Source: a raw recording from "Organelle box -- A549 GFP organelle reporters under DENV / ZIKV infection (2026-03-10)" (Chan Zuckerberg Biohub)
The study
Live A549 human lung adenocarcinoma cells, each well carrying one GFP-tagged organelle marker, were imaged in 3D every 6 hours on a spinning-disk confocal, in two uninfected replicate wells, a Dengue-virus well and a Zika-virus well.

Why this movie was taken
It is one field of uninfected control well A3, from a set of fields collected with this marker (31 uninfected, 16 Dengue, 15 Zika). It was not chosen for what it shows and may be uneventful. Left panel: GFP-tagged ACTB, a marker for the actin cytoskeleton, as a maximum projection that may not span the cells' whole depth, reduced in size, gamma 0.7, brightest parts possibly saturated. Right panel: label-free phase of the same field, one plane. There are only 4 frames, at 0, 6, 12 and 18 h after the first; filming began a few hours after virus was added to the infected wells. Scale 0.353 µm per pixel. Cells can move, divide or detach unseen between frames. Contrast is fixed across the set; bleaching, drift and focus are not corrected. No channel reports infection, and the machine-predicted channels are not shown.

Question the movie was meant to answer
How do the ACTB signal, cell shape and cell arrangement look over 18 h without virus, as a reference for infected wells?

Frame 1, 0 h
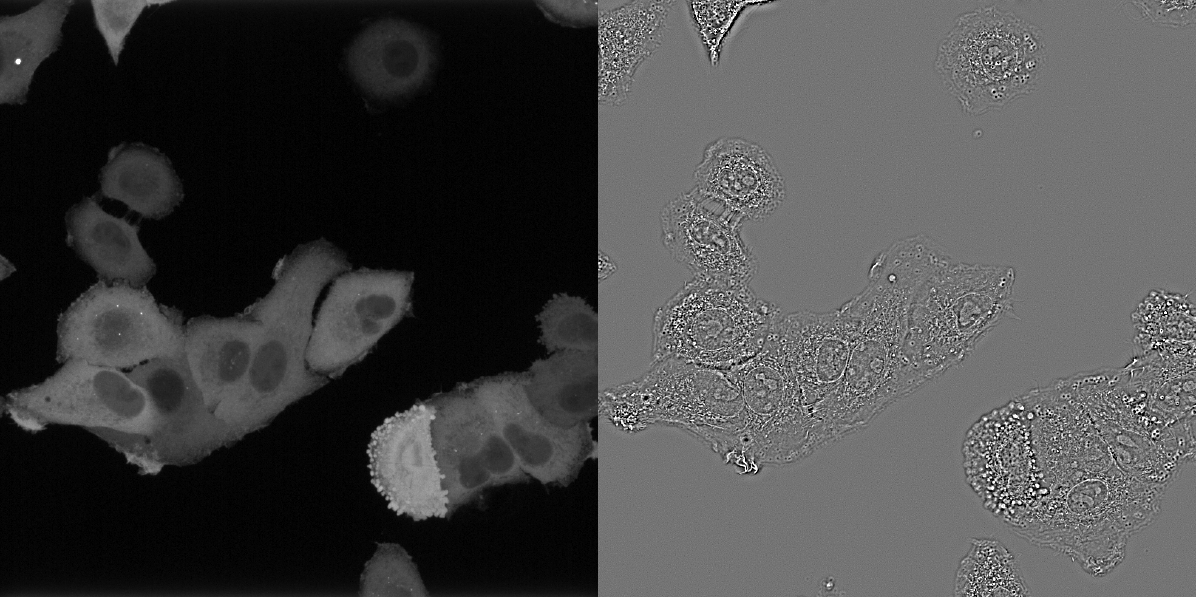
These are A549 cells, a lung adenocarcinoma line that grows as loosely cohesive epithelial islands. Their β-actin cycles between soluble monomers and filaments. Assembly at the margin pushes out lamellipodia and ruffles, while the myosin-loaded cortex under the membrane sets cell shape and tension. GFP-ACTB reports both pools, so the smooth cytoplasmic glow probably includes much unpolymerised actin, with the nuclei darker. This uninfected well asks how far shape, contacts and ACTB change without virus, so that changes in Dengue or Zika wells can be judged against it.

At the start, most cells are spread and adherent, in two islands with a few solitary cells and ample free space. ACTB concentrates in small ruffle-like patches at free edges, and few thick stress fibres stand out. Two cells above the larger island are joined by thin strands, either retraction fibres or remaining contacts. Cells differ in brightness, probably through tag expression and thickness. One cell at the island's tip has a lobed or fragmented nucleus, so nuclear irregularity exists here without virus.

The exception is a bright cell studded with rounded blebs, pressed against its neighbours. Its cortex is probably contracting and detaching from the membrane, but one frame cannot separate early death from division-related or reversible blebbing.

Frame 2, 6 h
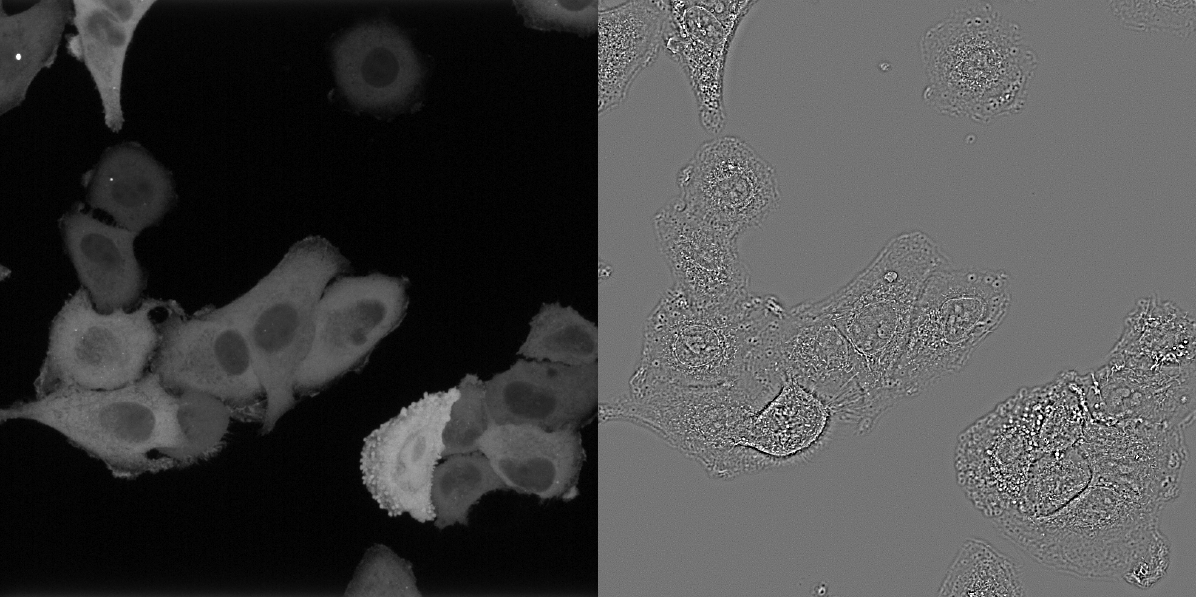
Over six hours the larger island has rearranged rather than grown, still with about six cells, which give up and make contacts. Its dim middle cell has drawn in from a broad sheet to a compact, thick dome with a sharp phase edge and fine ACTB fringes, probably retraction fibres, at its margin. Its nucleus no longer stands out as a dark oval. Early mitotic rounding, with the nuclear envelope opening to cytoplasmic actin, would explain this. It shows no ACTB-free chromosome plate like that of rounded cells in another uninfected field, so contraction or overlap with its brighter neighbour stays possible.

Beside it, a neighbour has drawn out a tapered tail, while the slit near the island's tip has largely closed. The upper pair has drawn together at one side, keeping some strands, which favours a maintained contact over final separation. A separate tapered cell has advanced its tip about 23 µm toward this pair.

The blebbed cell is still bright and blebbed but covers roughly a fifth more area, so it is spreading rather than shrinking. Brief mitotic blebbing and rapid death are therefore unlikely. Single blebs usually last only minutes (PMC4632591), so either its cortex keeps detaching and healing or these protrusions are unusually stable. Its flat neighbour, which had two touching nuclei, is replaced by two small dim cells, possibly its daughters.

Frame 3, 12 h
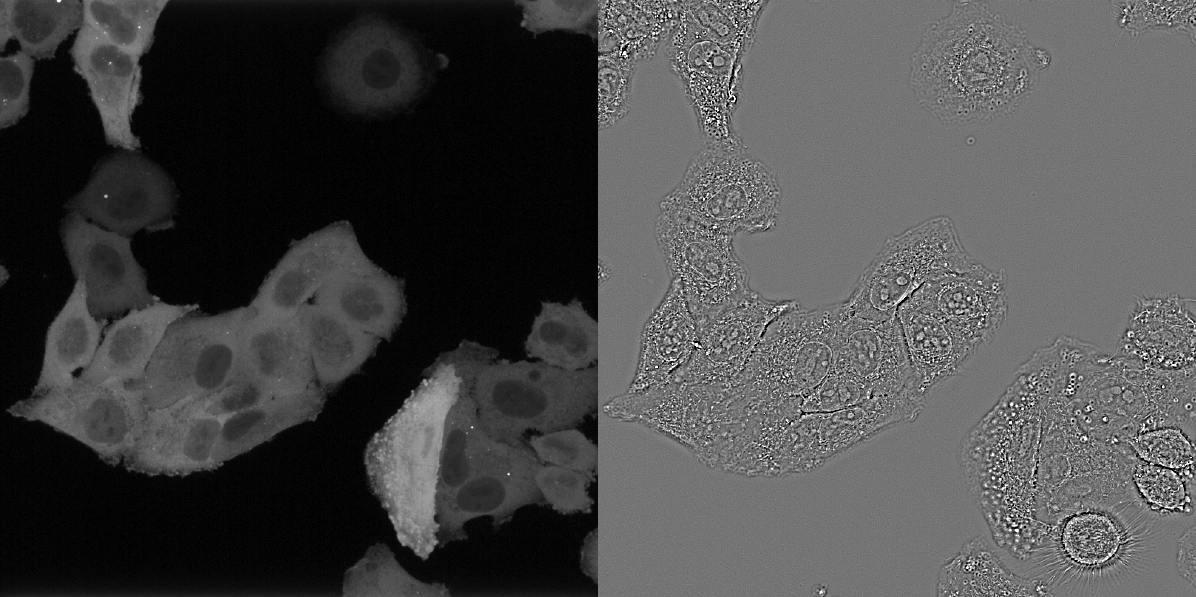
The larger island has probably grown mainly by division: about six nuclei have become about eleven, and no neighbour has obviously joined to account for them. The bright rounded-outline cell next to the upper pair is replaced by two similarly bright, narrower cells, probably daughters that inherited its tagged actin. The compact dome is gone, with close-set nuclei near its place, which strengthens the mitotic-rounding reading without proving it. The tapered tail has gone too, and the cells have spread into a more continuous sheet with few gaps. The separate tapered cell has now reached the upper pair.

In the second island, two small, phase-sharp cells sit side by side, likely recent daughters. Next to them, phase shows a sphere ringed by radiating retraction fibres, typical of mitotic rounding, though early detachment remains possible. It has almost no ACTB signal. A flat, equally ACTB-free cell with its own nucleus held this site at 0 and 6 h, so an untagged resident has probably rounded up; the ACTB view misses such cells entirely.

The blebbed cell has elongated from about 47 to 66 µm and covers more ground. Its border with its neighbour is now mostly smooth, while blebs persist on the free margin, so its cortex is probably stabilising first where it meets another cell.

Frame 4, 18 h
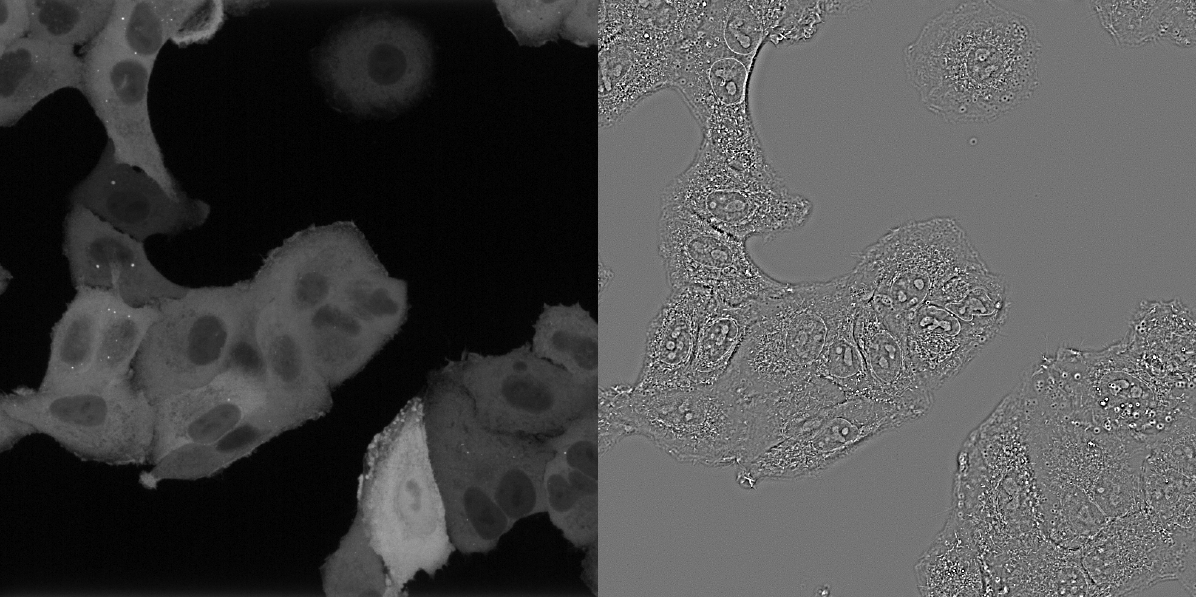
The blebbed cell continues to settle: it covers still more ground, its nucleus is clearer, and its ACTB-rich blebs are confined mostly to one free margin while its contact side is smooth. Its cortex has probably reattached to the membrane over much of the surface, which makes dying unlikely. Another cell now touches it on part of its formerly free side.

In the same island, the phase-visible sphere has gone, and flat, joined cells with almost no ACTB signal cover its site. Mitotic exit best explains this, because in other epithelial cells daughters respread into the mother's footprint (PMC7614879) and these share the sphere's lack of tag. Their parentage was still not seen, so detachment and replacement are not fully excluded. The two small, sharp-edged cells nearby have also flattened, as post-mitotic cells do.

The larger island still has about eleven nuclei, so this interval brought mainly rearrangement. Its bright, probable daughters now lie broadly side by side. The tapered cell has pushed its narrow front a further 16 µm or so along its dim neighbour in the upper pair, and the bridging cells form smooth concave edges, probably held taut by contractile actin. Lobed nuclei persist at the tip without virus.

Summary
Β-Actin assembly at free margins spreads A549 cells and makes small ruffles, while the contractile cortex sets their shape and tension and adhesions hold neighbours together. At 0 h the cells form loose islands with free space between them; the upper pair already touches the larger island. By 6 h that island has rearranged and one cell has drawn into a dome, possibly mitotic rounding. By 12 h about six nuclei have become about eleven, so most cells probably divided unseen, and a separate tapered cell has reached the upper pair, completing a chain to the island. In the second island, a flat cell without ACTB signal at 0 and 6 h has probably become the rounded cell with retraction fibres at 12 h, beside two compact probable daughters. By 18 h the chain has taut, concave edges, the compact cells have flattened, and flat ACTB-free cells, probably daughters, cover the sphere's site. One blebbed cell stays bright and attached throughout. It spreads in every interval, from about 780 to at least 1,180 µm², and its contact side is mostly smooth from 12 h, so its recovery is gradual.

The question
The movie answers partly. Without virus, cells in all four frames stay mostly spread and attached, with diffuse ACTB, darker nuclei, small edge ruffles and few prominent stress fibres. Cell cover rises from about 37% to 52% of the field in phase. Arrangement changes most between 6 and 12 h, as nuclei multiply, gaps close and groups link up; the links tighten by 18 h. Blebbing (0–18 h), rounding (12 h), irregular nuclei and unequal or absent ACTB signal all occur here, so none alone would indicate infection. Blebbed cells also appear in three other uninfected fields, two of them from the other control well, but their frequency is not known. Six-hour gaps hide divisions and detachment, and projected ACTB misses untagged cells and cannot separate monomer from filament. Pooled control fields are needed.

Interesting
1. The blebbed cell's contact side smooths by 12 h while blebs persist on the free margin (0–18 h). Adhesion may help stabilise its cortex, or the free side may simply be under less constraint. In migrating zebrafish germ cells, E-cadherin confines blebs to one region of the cell (PMC7588466), so a role for contact is plausible. The pattern is clear, the cause uncertain. Minute-scale imaging with an ezrin or myosin reporter, plus a caspase dye, would test it.

2. Island nuclei nearly double, from six to eleven, within one six-hour gap, while the solitary disc-shaped cell neither divides nor joins a group in any frame. Divisions may be partly synchronised, or isolation may slow cycling. Confidence is low, as this is one cell and the divisions are inferred. Histone and FUCCI reporters across many isolated and grouped cells would test it.

3. Irregular nuclei mark the island's tip at 0, 6 and 18 h; at 12 h only a small bud shows. Peanut-shaped or paired nuclei also occur in the second island and in other uninfected fields, so this is not special to the tip. They could reflect inherited chromosome or lamina defects, or crowding and cytoskeletal squeezing. The shapes are fairly clear, but the lineage is not. Lineage tracking with DNA and lamin labels would separate these.

